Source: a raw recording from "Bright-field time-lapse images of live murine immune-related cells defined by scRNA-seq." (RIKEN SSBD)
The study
The depositors filmed single live mouse cells in bright field, then isolated each with an automated cell picker and profiled it by single-cell RNA sequencing, which gave its type. One set covers three cell lines (T cell, leukemia, hematopoietic progenitor); another covers primary CD4+ T, CD8+ T and B cells from blood.

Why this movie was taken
It is one recording of many, made so that each cell's images are paired with a type defined by sequencing. It was not picked for any event and may be uneventful. This cell was assigned to the T cell line; the three lines were imaged as a mixture (inferred from the file name). No treatment or control is recorded; medium, temperature and substrate are unknown. Greyscale transmitted light, Nikon Ti2-E, 20x objective, one focal plane; brightness is optical contrast and depends on focus, not a reporter. 30 frames, 1 min apart, 0 to 29 min. The field is 32 x 32 µm, enlarged 4x to 0.08 µm per pixel, with fixed contrast and no frames dropped or averaged. The crop appears re-centred on the cell in each frame (inferred), so travel cannot be read. Any other cell in view is of unknown type.

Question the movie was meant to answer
What do the shape, outline and internal texture of this cell look like over 29 min, and do they change?

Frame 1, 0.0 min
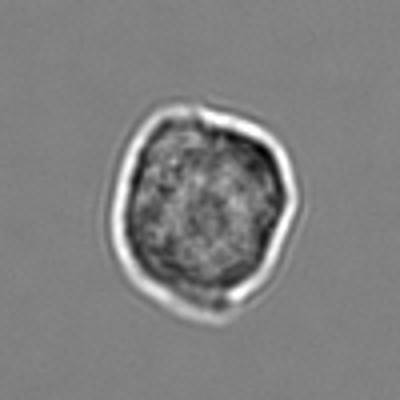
This is a single mouse cell from a T cell line, alive and unlabelled, so all contrast comes from refraction at its edge and organelles. A lymphoid cell of this kind normally has a large nucleus within a thin shell of cytoplasm holding mitochondria, vesicles and lysosomes. Beneath the membrane, an actomyosin cortex sets the shape: even tension rounds the cell, while local actin growth or weakened membrane-cortex attachment lets the surface bulge. The recording asks how much outline and texture vary over 29 min in a cell whose type was later assigned by sequencing; no stimulus is recorded.

The cell now looks intact, with a sharp refractile boundary and dense, granular contents. At roughly 14 by 17 µm including the bright rim, it is far larger than a resting blood T cell, as expected of a growing line. It is not a relaxed sphere: its sides are flattened between blunt corners, and at the lower end a paler cap lies outside the dark inner margin, with a break in the rim there and another at the top. The cap is probably a shallow bleb or broad protrusion of organelle-poor cytoplasm, suggesting an active cortex, though one frame cannot show movement. The nuclear border cannot be traced with confidence, and I see no cleavage furrow.

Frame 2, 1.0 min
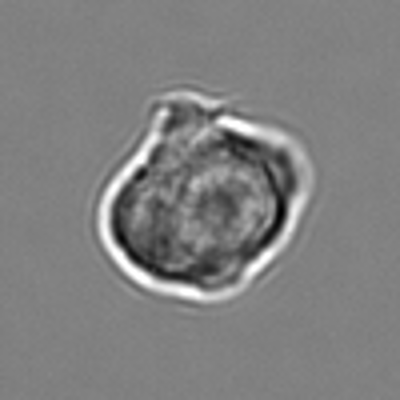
The cell is actively remodelling its surface: within a minute its cortex has let out a new blunt protrusion about 5 µm wide at the top, where the rim was already interrupted, and the flank beside it has turned concave. A second, paler cap now swells at the upper right, outside a dark curved line, while the earlier lower cap has largely gone, leaving a small pale pocket. This supports the earlier reading of that cap as a dynamic protrusion, although rolling of the cell could account for part of the rearrangement.

The upper-right cap looks like a bleb: pressure from actomyosin contraction probably pushed clear cytoplasm through a weak spot, with the dark line perhaps marking the old cortex or the edge of the organelle-rich interior. The top protrusion has grainier contents and could be a bleb or actin-driven. Inside, a rounded body roughly 8 µm across with a darker centre is now more distinct, possibly the nucleus with a nucleolus, though a focus shift could also reveal it.

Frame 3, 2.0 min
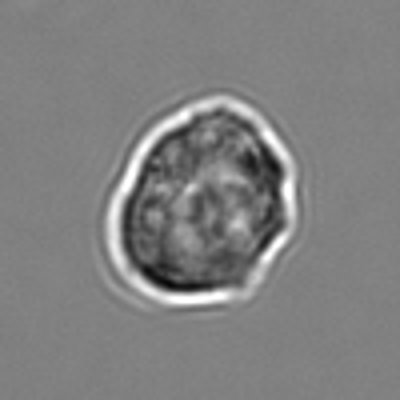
The cell has taken both protrusions back into a compact, egg-shaped outline of about 15 by 17 µm, so each lasted no more than about two minutes. That limit is compatible with blebs, which shrink as actin and myosin reassemble beneath the bare membrane and pull it in; in T lymphocytes depleted of Arp3, they expand over about 19 s and retract over about 32 s (PMC7028084). A whole cycle can therefore fit between two of these images, and brief actin-driven ruffles would meet the same limit. The upper-right cap, now replaced by a straight flank close to the dark interior, fits a bleb best. The top protrusion may not simply have withdrawn: the concave flank beside it has filled out into a broad taper, so cytoplasm could have flowed in and widened its base, or the cell may have rolled.

The cortex is still uneven, because the lower-right side has become flat to slightly concave between two corners, probably from local contraction or membrane folding. The rounded body with a dark centre no longer stands out among coarse patches, which leaves its identity as nucleus and nucleolus unconfirmed; rotation or defocus could hide it.

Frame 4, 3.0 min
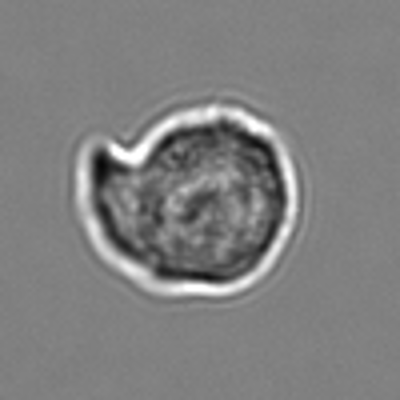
The cell has broken out of its compact shape again, raising a broad lobe at the upper left set off from the rounded body by a sharp notch. It formed within a minute on a flank that had been smooth, so protrusion is not confined to the sites used at 0 and 1 min, unless the cell rolled. Unlike the pale caps earlier, this lobe has grainy contents continuous with the cytoplasm and a narrow, dark tip. That fits a clear pressure-driven bleb less well; local actin growth, or contraction at the notch squeezing cytoplasm to one side, is more likely. A membrane fold rolled into profile could look similar.

The lower-right side, flat to concave a minute ago, has rounded out, so that indentation was transient. Opposite the lobe, the body is smoothly curved, but one frame of asymmetry does not establish migratory polarity. Inside, a dark elongated patch with a paler surround is again distinct near the centre. It may be the earlier nucleolus-like feature, but I cannot trace it through the previous frame.

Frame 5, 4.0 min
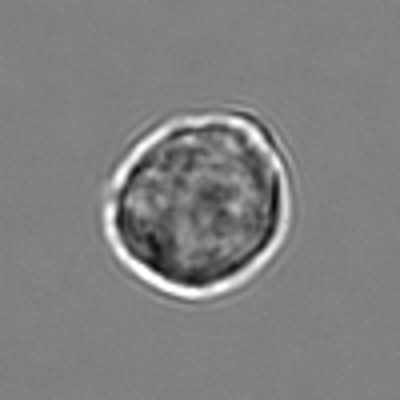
The cell has pulled itself into its most compact shape so far: the upper-left lobe and its notch are gone, leaving a blunt-cornered, nearly round outline about 15 µm across, down from about 17 µm at its widest. The lobe therefore stayed in profile for less than two minutes, like the earlier protrusions. Cortical contraction probably drew its grainy cytoplasm back into the body, with the spare membrane taken up in folds or microvilli too fine to resolve here. The smaller outline could also mean the cell thickened along the optical axis, or rolled so that the lobe now lies above or below the body.

Rolling remains plausible because the internal pattern has changed too: the elongated central patch has given way to diffuse mottling, and a dark streak lies near the lower-left edge, perhaps a membrane fold. The surface is not fully even, with a rim break on the left flank and a stepped, double edge at the upper right that may be a shallow protrusion or fold.

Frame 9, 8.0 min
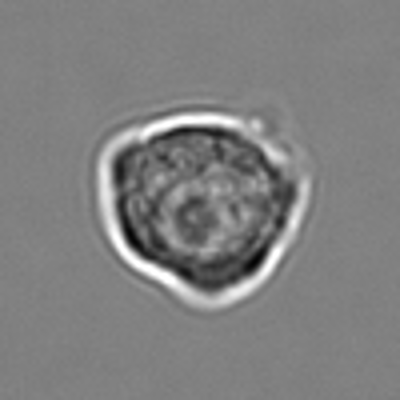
The cell's compact state at 4 min was only a pause: it has kept throwing out and withdrawing protrusions, each in profile for less than two minutes. At 5 min a broad lobe bulged at the lower left beside a sharp notch and a thin, blurred flap. By 6 min both had gone, a knob about 5 µm wide stood at the upper right, and the flank below it had swollen into a low, grainy bulge with a thin rim. Both had flattened by 7 min. The cell is now angular, about 16 by 17 µm, with a faint veil of membrane outside a broken rim at the upper right, probably a thin fold or bleb partly out of focus.

The spread of sites suggests local, short-lived imbalances of cortical tension and actin growth rather than a fixed leading edge. Meanwhile a pale rounded region with a dark centre about 3 µm across has stayed near the middle since 5 min and is now clearest. This strengthens the nucleus-and-nucleolus reading, though without a DNA label. It says little about tumbling, because a body within about 1 µm of the cell's centre would stay there however the cell turned.

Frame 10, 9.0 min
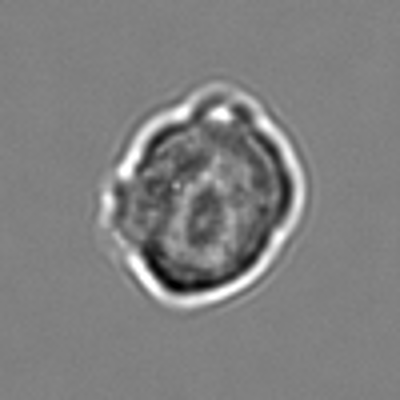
The cell has bulged at two sites at once, on flanks whose rims were nearly continuous a minute ago, as if its cortex had weakened at both. At the top, it has raised a smooth dome about 5 µm wide and 2 µm high, with a thin outer edge and few visible granules. This is one of the clearest bleb-like shapes so far: probably membrane pushed off the cortex by cytoplasmic pressure, with the bright patch at its base either the old body edge or light focused by the dome. On the left, a broader bulge with a weak, broken rim contains grainy cytoplasm, so it may be an older bleb already filled with organelles, or an actin-driven lobe. Meanwhile the veil at the upper right has gone and a continuous edge has returned.

The nucleolus-like centre persists but now looks elongated, about 3 by 4.5 µm, within a pale region tapering toward the dome. Cortical squeezing could deform the nucleus, but partial rotation or refocusing could do the same.

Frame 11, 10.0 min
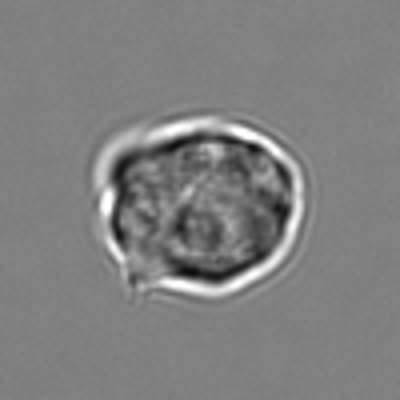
The cell has withdrawn its top dome within a minute, going from about 18 µm to about 14.5 µm tall while its width stays near 17 µm. A continuous rim with a dark inner margin has returned where the dome stood, so its life in profile was under two minutes, as expected if cortex reassembled and pulled the membrane back. Because the cell did not widen in step, the outline does not show where the withdrawn volume went; it could have thickened along the optical axis. The left bulge did not retract in the same way: it has merged into a broad, grainy left side with a more continuous edge, which favours a lobe filled with cytoplasm over a clear bleb.

At the lower left, the cell now has a small pointed tip, about 2 µm, at a gap in the rim with pale, organelle-poor cytoplasm behind it. A fine actin-based projection, retraction tail or membrane fold could each look like this.

The nucleolus-like centre is rounder again, about 3.5 µm, and the pale streak beside it keeps a similar slant. This favours reshaping around a fairly stable interior over wholesale rolling.

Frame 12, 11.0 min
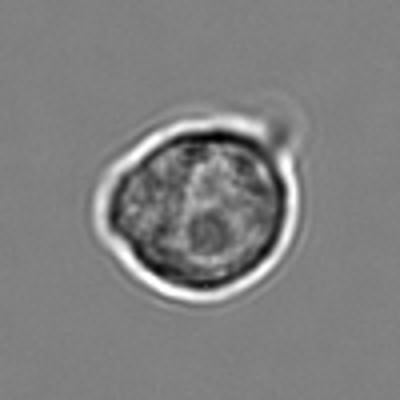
The cell has sealed the lower-left gap and pulled in its pointed tip within a minute: a continuous rim and dark inner margin now cross that site, leaving a flat to slightly concave flank. So short a life argues against a fixed retraction tail, leaving a brief actin-based projection or fold. Most of the body is now smoothly rounded, about 16 by 15 µm, suggesting more even cortical tension, while the grainy left lobe persists as a blunt taper.

At the upper right, the cell has put out a faint, organelle-poor veil 3 to 4 µm across through a new rim break. The dark margin continues beneath it, as expected of membrane lifted off a persisting cortex, though an out-of-focus ruffle could look the same. Protrusions appeared near here at 1, 6 and 8 min, but others have opened at the top, left and lower left, so these returns do not yet single out one weak patch.

The nucleolus-like body, still about 3.5 µm, is sharper within a tapering pale region, strengthening the nuclear reading; refocusing may contribute.

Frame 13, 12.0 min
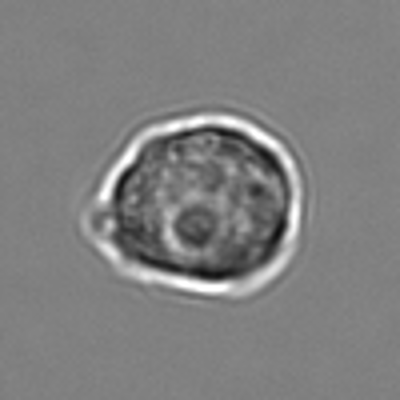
The cell has drawn in or folded away its upper-right veil within a minute, restoring a continuous rim there, while a new protrusion about 3 µm across has opened at the end of the grainy left lobe. The new one has a thin edge, a small dark spot and little visible granularity, and lies outside the dark margin of the body. That suits a small bleb, although a membrane fold or compact actin-based projection remains possible. It sits about 6 µm from the 10 min tip, and nearer the stretch that bulged at 9 min, so it does not show the lower-left gap reopening.

The lower-right edge has become broader and layered, probably a shallow fold or bulge partly out of focus.

The nucleolus-like body keeps its size, about 3.5 µm, and is more sharply bounded, with a pale crescent beside it. Its persistence supports a stable nuclear interior, but the tapering pale region above has broken into mottling, so slight rotation or refocusing probably contributes.

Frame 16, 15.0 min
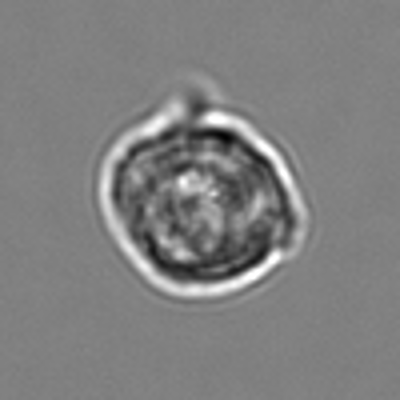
The cell keeps cycling between protruding and rounding up, and its surface has again bulged at changing sites. By 13 min the small left protrusion had gone, leaving a blunt taper, and a notched bulge stood at the upper right. At 14 min the cell rounded to about 15 µm, but its left rim stayed broken, with a faint veil and a fine thread about 2 µm long outside it. The thread could be a filopodium-like projection, a retraction fibre or a fold seen edge-on. Now that flank has a continuous rim, while a blurred protrusion about 4 µm wide rises through a gap at the top and a shallow shoulder swells at the lower right. The dark neck at the top may be cytoplasm entering a bleb, though an out-of-focus ruffle is possible.

The nucleolus-like body was blurred at 13 min, recognisable at 14 min, and is now lost among coarse patches. Until then it had lain about 2 µm to the same side of the cell's centre since 10 min, so the cell had probably turned little. So abrupt a change favours rotation or refocusing over nuclear reorganisation.

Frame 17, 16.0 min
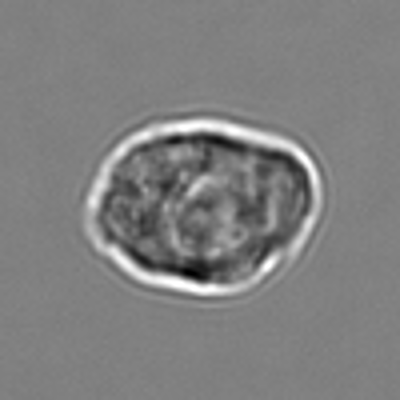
The cell has withdrawn its top protrusion within a minute and stretched sideways, from about 16.5 µm to 19 µm wide and about 14 µm tall, the most elongated outline noted so far. A continuous rim with a thick dark inner margin now crosses the top, as expected if cortex has closed that site. Here, unlike at 10 min, loss of a top protrusion coincides with clear widening, so contraction may have pushed cytoplasm toward both ends, which are grainy and filled; rolling to show a longer axis could add to this or explain it. The lower-right shoulder has spread into a broader taper, but the rim remains split there, and a notch beside the left end marks a shallow bulge. I see no waist or furrow, so elongation alone does not suggest division.

Inside, a rounded region about 6 to 7 µm across, edged by a pale arc, has emerged from the coarse patches. It may be part of the nucleus, but without a single dark centre I cannot match it to the earlier nucleolus-like body.

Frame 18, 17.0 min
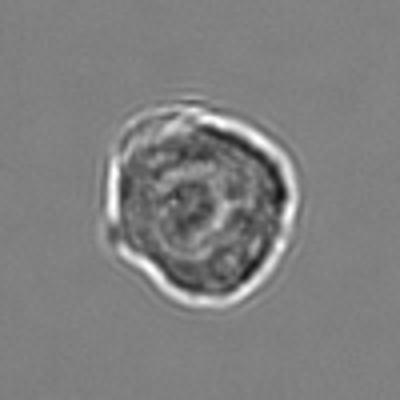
The cell has drawn in its elongated ends within a minute, going from about 19 by 14 µm to 15 by 16 µm, while its cortex has released a new bleb-like cap at the upper left. Cortical contraction at the ends probably raised internal pressure and pushed fluid through a weak patch: the cap is about 6 µm wide and 2 µm high, thin-edged and nearly granule-free, and a line at its base probably marks the old cortex. Rolling toward an end-on view could also shorten the outline, and an out-of-focus ruffle could mimic the cap.

The split lower-right rim has closed, while a small gap with faint material outside it has opened on the left, below the cap, beside a slightly concave flank.

A rounded region 6 to 7 µm across, edged by pale arcs, is again present, now with several dark patches inside. Its similar size supports a nucleus, perhaps with nucleoli or dense chromatin, though some arcs may be diffraction. The brief elongation, without a furrow, still gives no sign of division.

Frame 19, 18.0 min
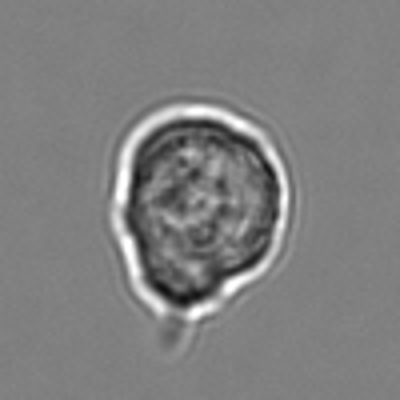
The cell has closed the upper-left bleb within a minute and moved its protrusive activity to the opposite end. A continuous rim with a dark inner margin now crosses the cap site. The flank there stays full and rounded, so cortex may have rebuilt beneath the expanded membrane as cytoplasm filled it, rather than simply pulling it back. The left gap has closed too.

The body, now about 14 by 17 µm, tapers to a blunt lower end beside a concave flank. From a rim gap there the cell extends a faint, organelle-poor projection about 3 µm wide and 4 µm long. Contraction around the taper probably drives fluid out as a bleb, but its narrow, blurred form also fits an actin-based projection or membrane fold. The shape resembles the uropod of polarised T cells, though one frame cannot establish polarity.

The 6 to 7 µm rounded region has dissolved into mottling with small dark spots, again leaving the nucleus unconfirmed; rotation or refocusing is likely.

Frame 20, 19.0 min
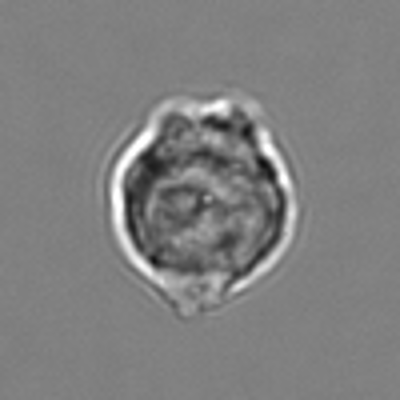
The cell is now pushing out at both ends at once, while its flanks keep a continuous rim. At the lower end, the narrow projection has given way within a minute to a pale, pointed cap about 5 µm wide and 3.5 µm long, set off from the granular interior by a dark line. Its cytoplasm is clear apart from a small spot, so fluid has probably filled a bleb beyond the old cortex, though a thin ruffle is possible. The grainy taper has gone, which weakens my uropod comparison, since uropods in migrating T cells usually hold organelles.

At the opposite end, a smooth cap of cortex has become a broad, grainy shoulder with two blunt knobs and a faint, broken rim. Contraction along the flanks could drive both bulges, but local actin growth better suits the filled knobs.

Between them lies a rounded region about 7 by 9 µm, partly edged by a pale arc. It may be the nucleus, although refocusing could also have revealed it.

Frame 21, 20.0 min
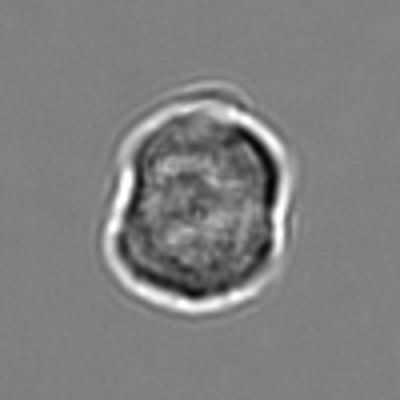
The cell has closed the pointed lower cap within a minute, and a continuous rim with a thick dark inner margin now bounds a broad, grainy end there. The end has widened rather than simply shortened, so cortex may have reassembled as organelle-rich cytoplasm filled the space. The cap could equally have retracted and the end then reshaped, since a minute is long enough for both.

At the opposite end, the two knobs have merged into or been replaced by a smooth dome, and a thin, clear crescent about 6 µm wide and 1.5 µm high has lifted outside its rim. The rim persisting beneath suits membrane peeling off the cortex in an early or shallow bleb, though an out-of-focus ruffle is possible.

Both flanks are now slightly concave, giving a shallow waist about 13 µm wide, probably from cortical contraction that could press cytoplasm toward both ends. The dents are offset and granular contents run uninterrupted between the halves, so this is not convincing evidence of a cleavage furrow. The rounded region has faded into mottling, leaving the nucleus unconfirmed.

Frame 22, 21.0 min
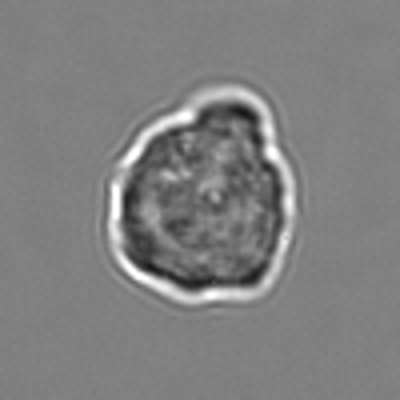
The cell now carries a filled knob about 6 µm wide and 2 to 3 µm high at its upper end, where a thin crescent stood a minute ago, while its waist has relaxed. The knob overlaps the crescent's site, though its centre is about 2 µm farther toward the right flank, and it has a full-strength rim, a dark inner margin and grainy contents continuous with the body. The crescent may have been a bleb that cytoplasm filled as new cortex formed beneath its membrane. It may also have retracted before a second, neighbouring bulge rose, because the reformed cortex of a bleb can drive either its retraction or a consecutive bleb (PMC9337749); an actin-driven lobe or refocused ruffle could look similar too. The notches on either side probably mark cortex still holding tension around the knob's base.

Both flanks have rounded out, so the waist was a passing indentation, further weakening any case for cleavage. The lower end has become flatter, with a shallow dent, perhaps as contraction there helped press cytoplasm toward the knob.

Inside, a pale arc again borders part of a rounded region, possibly the nucleus. A ring about 1 µm across near the centre could be a vesicle or a diffraction effect, so it does not confirm a nucleolus.

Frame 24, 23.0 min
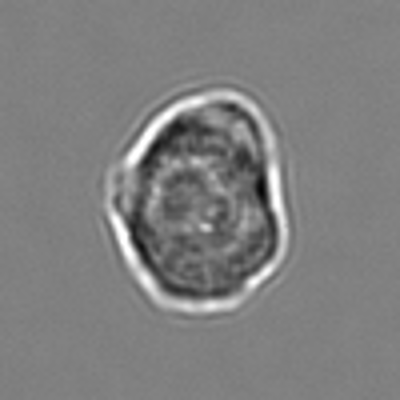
The cell has finished with its upper knob and built a new protrusion from the same end. By 22 min the knob had flattened, and a clear cap about 6 µm wide had lifted through a rim gap at the upper right, outside a persisting dark margin. Now a continuous rim encloses that end in a smooth taper, with pale, granule-poor pockets just beneath it. This suits a bleb whose membrane has regained cortex before organelles fully refilled it, although a refocused fold could look similar. The cell has lengthened to about 17.5 µm, while its right flank is slightly dented, perhaps by contraction pushing cytoplasm toward the ends.

On the left flank, where the rim was continuous at 22 min, a new cap about 4 µm wide and 1.5 µm high has opened outside the dark margin, probably another small bleb.

A rounded region about 7 µm across, partly edged by pale arcs, has stayed recognisable near the centre since 21 min, modestly strengthening the nuclear reading. Its changing internal spots still do not identify a nucleolus.

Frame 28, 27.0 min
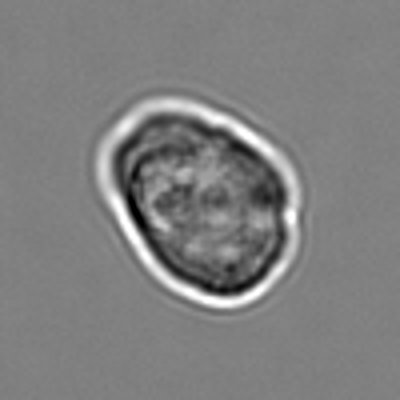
The cell has cycled through further bulging and now has a sealed, elongated outline. By 24 min the small left cap had given way to a longer, lower bulge on the same flank, 7 to 8 µm long and about 1 µm deep, with a full rim outside a persisting dark line; the cap may have spread and regained cortex, or a second bulge replaced it. By 25 min that flank was flush, but the rim had broken along the upper left, with faint membrane outside, and a second gap lay near the top. A weak veil remained at 26 min as the cell became more compact. It has since lengthened within a minute to about 18 by 14 µm, probably by contraction along its long flanks, though rolling could contribute.

At the upper-left end, a crescent of cytoplasm lies between a full rim and a curved dark line. This suggests a bleb that rebuilt its cortex while the old boundary persisted, although a fold could look similar. The right flank has a small notch, but the opposite side is smooth, so this is not a furrow.

Two dark bodies, about 2 to 3 µm across, were distinct at 25 min in a pale region; similar patches lie there now. This makes nucleoli more plausible than my last note allowed, though the blurred 26 min view prevents firm tracking.

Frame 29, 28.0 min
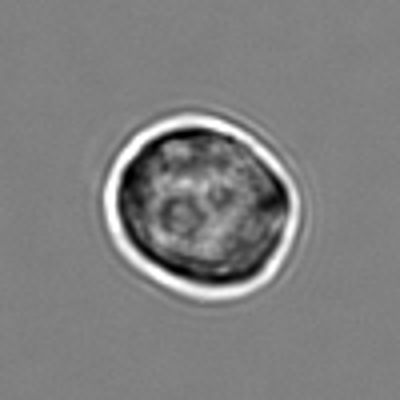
The cell has rounded up within a minute, from about 18 by 14 µm to 15.5 by 15 µm, and its rim is now continuous with no protrusion in profile. More even cortical tension probably drew the long ends in, although rolling toward an end-on view could also shorten the outline. At the upper left, the crescent and its curved inner line have given way to a single thick dark margin, as expected if the old bleb boundary dissolved and cytoplasm filled the space. The notch on the right flank has smoothed into a blunt corner, where a dark wedge persists, perhaps a remaining membrane fold.

The two internal bodies are clearer and keep nearly the same spacing, which favours real structures over passing mottling and argues against extensive rolling. The larger, about 3 µm across, now looks like a dark ring with a paler centre. Nucleoli remain plausible, but a vacuole or a focus shift could produce that ring. Given its earlier cycles, this compact state may be only another pause.

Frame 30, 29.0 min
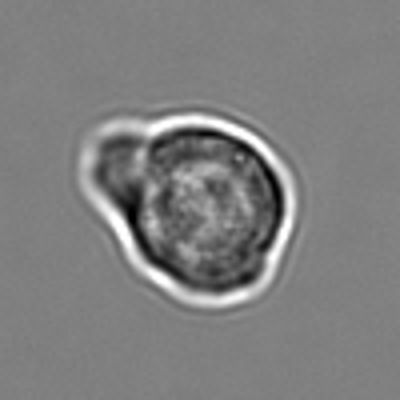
The cell's rounded state at 28 min was indeed only a pause: within a minute it has pushed out a lobe about 5 µm across at the upper left. The lobe has a smooth, weaker rim and few granules, and a pale line separates it from the body, while the rest of the outline stays sharply bounded. This suits a large bleb driven by contraction-generated pressure, with the dark wedge at its neck perhaps marking persisting cortex. An out-of-focus, actin-driven lobe could look similar. It stands on the flank that carried a crescent at 27 min, perhaps a return to a recently rebuilt patch of cortex.

A small step in the lower-right edge may be a second, shallow bulge or fold. Inside, a rounded region about 7 to 8 µm across is partly edged by a pale arc, probably the nucleus. The ring has blurred into patches, which lie roughly where the two bodies were, so the cell has probably turned little in the plane, but nucleoli remain unconfirmed.

Over 29 min, the cell repeatedly changed shape through brief protrusions, without visible division or a lasting front. Texture changed too, but rotation and focus limit what that reveals. The last lobe's fate is unknown.

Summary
A lymphoid cell's shape reflects a balance between actomyosin cortical tension, internal pressure and membrane-cortex attachment. In this T cell line cell the balance probably kept tipping locally: the surface bulged, resealed or filled, then bulged elsewhere. Two protrusions at 1 min were gone by 2 min. A grainy lobe rose at 3 min and was gone at 4 min, and a clear dome appeared at 9 min and was gone at 10 min. Sites lay all round the outline, with no patch clearly favoured over the whole movie. The cell also lengthened and rounded, reaching 19 by 14 µm at 16 min, about 15 by 16 µm at 17 min, 18 by 14 µm at 27 min and nearly round at 28 min. A clear crescent at 20 min was replaced by a grainy knob at 21 min, and a large lobe stood out at 29 min. Pressure-driven blebbing probably explains the clear caps, while actin growth may explain some grainy lobes. The cell did not divide, visibly lyse or keep a lasting front.

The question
The movie answers the outline part clearly and the texture part only partly. The cell is about 14 to 19 µm across, with a sharp edge repeatedly interrupted by protrusions. Its outline changes within a minute, as shown at 0 to 4, 8 to 10, 15 to 21 and 27 to 29 min. Its interior stays granular, but the pattern shifts: a nucleolus-like body is distinct at 8 to 12 min, recognisable at 14 min and lost among coarse patches at 15 min. A rounded region, possibly the nucleus, is recognisable at 21 to 23 and 29 min, and two dark bodies are distinct at 25 and 28 min. Nucleoli can be seen without labels in suspended T cells by holographic microscopy (PMC11169520), so that reading is reasonable. With one focal plane and no nuclear label, rotation and refocusing cannot be separated from internal reorganisation. Two other cells assigned to this line also change outline over minutes, and one shows a similar central dark body, but three cells cannot define what is typical.

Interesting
1. Clear caps may mature into grainy lobes. In the 20 to 21 min sequence, cytoplasm may fill a bleb as new cortex forms beneath its membrane. Confidence is low: the two shapes are centred about 2 µm apart, and blebs in Arp3-depleted T lymphocytes expand and retract in under a minute (PMC7028084), so they could be separate events. Imaging membrane and F-actin labels every 1 to 2 s, with and without myosin II inhibition, would test this.

2. Protrusions lack a preferred site. Weak or broken stretches of rim are no more concentrated in direction than chance would give, whereas a leukemia cell from the same dataset keeps a protrusion at one end. This argues against a stable front or a single weak patch. Confidence is moderate, since rotation could scatter a fixed site. Tracking labelled ezrin or another ERM protein in 3D would show whether blebs start where it is sparse.

3. Shortening along one direction tends to accompany lengthening across it, most clearly at 16 min. Over the 29 intervals, changes in height and width oppose each other moderately (correlation about -0.4), but not every case fits: at 10 min the cell lost its top dome without widening. Contraction moving cytoplasm between regions could explain this; confidence is low to moderate, because turning of an elongated cell would look similar. Fast 3D volume imaging with a myosin II reporter would separate these. Viability dyes and an annexin V control would check whether the blebbing reflects stress or early apoptosis.

